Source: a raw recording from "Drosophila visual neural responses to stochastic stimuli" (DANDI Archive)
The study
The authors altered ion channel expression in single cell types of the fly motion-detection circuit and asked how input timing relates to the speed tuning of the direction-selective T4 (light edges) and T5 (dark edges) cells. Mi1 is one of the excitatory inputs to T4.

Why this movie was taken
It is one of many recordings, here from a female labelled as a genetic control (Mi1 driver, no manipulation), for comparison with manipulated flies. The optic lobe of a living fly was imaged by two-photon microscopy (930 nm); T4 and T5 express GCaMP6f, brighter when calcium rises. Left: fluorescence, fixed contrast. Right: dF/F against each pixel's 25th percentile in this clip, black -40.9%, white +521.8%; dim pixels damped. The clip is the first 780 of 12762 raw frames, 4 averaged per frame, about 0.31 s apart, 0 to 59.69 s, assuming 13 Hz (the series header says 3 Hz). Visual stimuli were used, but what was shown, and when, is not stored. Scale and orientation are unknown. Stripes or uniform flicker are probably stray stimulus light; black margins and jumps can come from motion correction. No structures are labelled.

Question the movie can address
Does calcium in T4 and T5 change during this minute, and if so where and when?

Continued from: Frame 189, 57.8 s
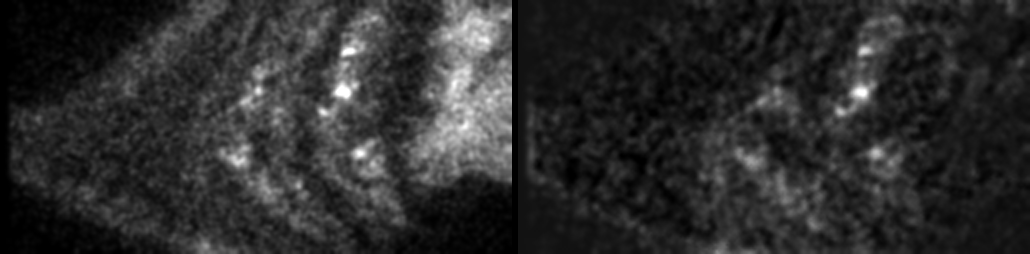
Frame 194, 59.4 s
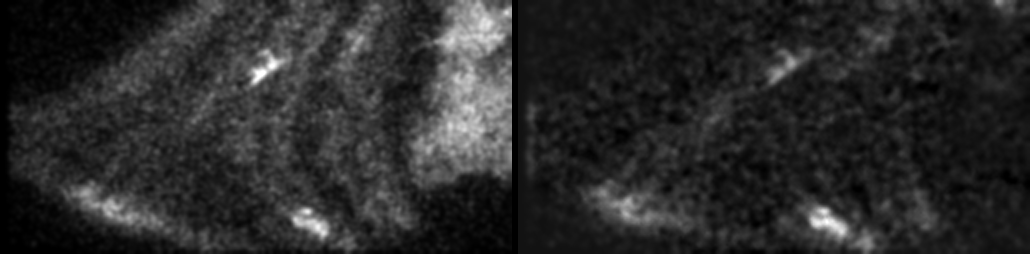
T4 and T5 terminals carry this bout farther toward the opposite band ends, clear most of their calcium, then start responding again. By 58.2 s, sites ahead of the earlier clusters brighten in a band near the bright mass and one farther out, while trailing sites fade. This stepwise handoff supports one feature crossing retinotopic columns, rather than separate stimulation. The outer band dims by 58.8 s and the near one by 59.1 s, so preferred-direction drive probably ended in one layer first.

Two small sites at the lower band ends rise at 59.1 s and become an intense cluster by 59.4 s, as a weakly lit site in the outer band flares again. Raw fluorescence far exceeds their surroundings, so this is fresh calcium entry. Two distant regions active together suggest a second feature or wider pattern.

The lower strip flares with them, its fluorescence doubling by 59.4 s while the tissue moves little and the other strip stays at rest. As in the first bout, calcium has probably entered the dendrites of one of the two cell types at the same time as terminals at both ends of the outermost band.

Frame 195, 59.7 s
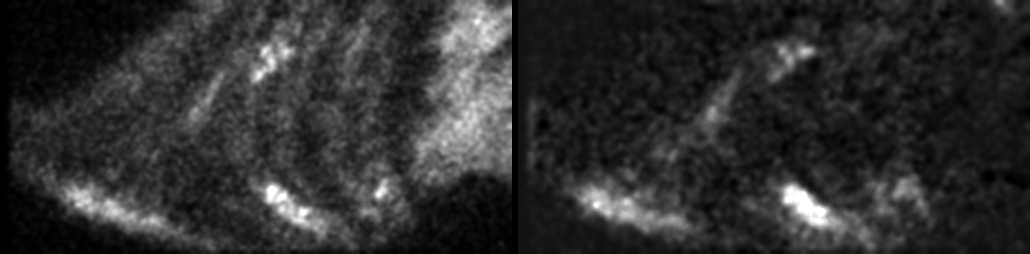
T4 and T5 terminals near the lower band ends are still gaining calcium as the clip ends, and the response is recruiting more sites. The intense cluster lengthens along its band toward the middle, and its newest part is now among the brightest terminals. A weaker site lights up in a band closer to the bright mass. The cluster nearer the opposite ends persists and broadens. The mass's edge moves much less than the cluster's front advances, so this is calcium entry.

The growth away from the lower ends fits a new feature entering neighbouring columns in the direction seen at 57 to 58 s, and it starts almost exactly 48 s after the matching event at 11.1 s, probably as part of the same recurring sequence. Simultaneous activity in distant regions suggests a wide or multi-part pattern.

The lower strip brightens further and along more of its length, and the thin process crossing the chiasm toward the outermost band's upper cluster doubles its response. Calcium is therefore probably present in dendrites, axons and terminals of the same population at once, as it was at 11.1 to 11.7 s.

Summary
In other work, T4 and T5 dendrites compare differently timed inputs, including Mi1 for T4, so motion in one direction depolarizes them and opens calcium channels. Their axons carry this signal to direction-specific lobula plate layers, probably the four curved bands here. The two strips beyond the bands are probably the T4 and T5 dendritic layers, with axons crossing between them, and the bright mass probably cell bodies.

The terminals rested until about 8 s. From 8.3 s calcium entered sites in several bands; from 11.1 s a second group advanced away from the lower band ends, and most sites had cleared by 13.8 s. A single sweep ran the same way from 23.1 to about 25 s. A bout from 32.3 s swept toward the lower ends by 35.4 s, then drove paired sites from 36.6 to 38.5 s. Another sweep toward the lower ends ran from 46.2 to 47.4 s, after a weak start at 44.9 s. Activity from 56.6 s moved away from those ends, and a new front began there at 59.1 s. These sequences fit motion crossing retinotopic columns, with extrusion clearing calcium behind it.

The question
Yes: calcium in the T4/T5 population changes, in discrete episodes rather than continuously. Strong terminal responses occupy compact sites in several bands at about 8.6 to 14, 23.1 to 24.6, 32.6 to 38.2, 46.2 to 48 and 56.6 to 59.7 s. The lower strip responds at about 10.5 to 13, 33.8 to 35.4 and 59.4 to 59.7 s. The mass changes only slightly, apart from one spot, probably a cell body, that fills slowly from 8.3 s. Raw fluorescence rises with dF/F, and the events survive correction for tissue displacement.

The movie shows where and when clearly for strong sites, less so for weak stripes and borders. It cannot assign terminals to T4 or T5, name the stimulus, or measure speed tuning or Mi1's contribution.

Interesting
1. *A 48 s cycle of 12 s steps.* Fronts cross the lower band ends near 11, 23, 35, 47 and 59 s, and activity patterns match best 48 s apart. Two other Mi1-control flies also repeat best at 48 s and are active at similar times, so a shared stimulus clock is very likely. Test with the stimulus log.

2. *Strips that alternate.* The lower strip responds strongly with the sweeps at 11, 35 and 59 s but not at 23 or 47 s, when the other strip rises weakly. With direction reversing every second step, this would fit light and dark edges alternating between T4 and T5. The lower strip's signal is secure; the other's is weak and could include focus change. Test by labelling T4 and T5 separately.

3. *Two layers with opposite preferences.* The outermost band dominates sweeps away from the lower ends and its neighbour sweeps toward them, as expected of the front-to-back and back-to-front layers [PMC5582866]. The two bands nearer the mass respond in both directions, through other tuning or imperfect selectivity. Test with single-direction edges.

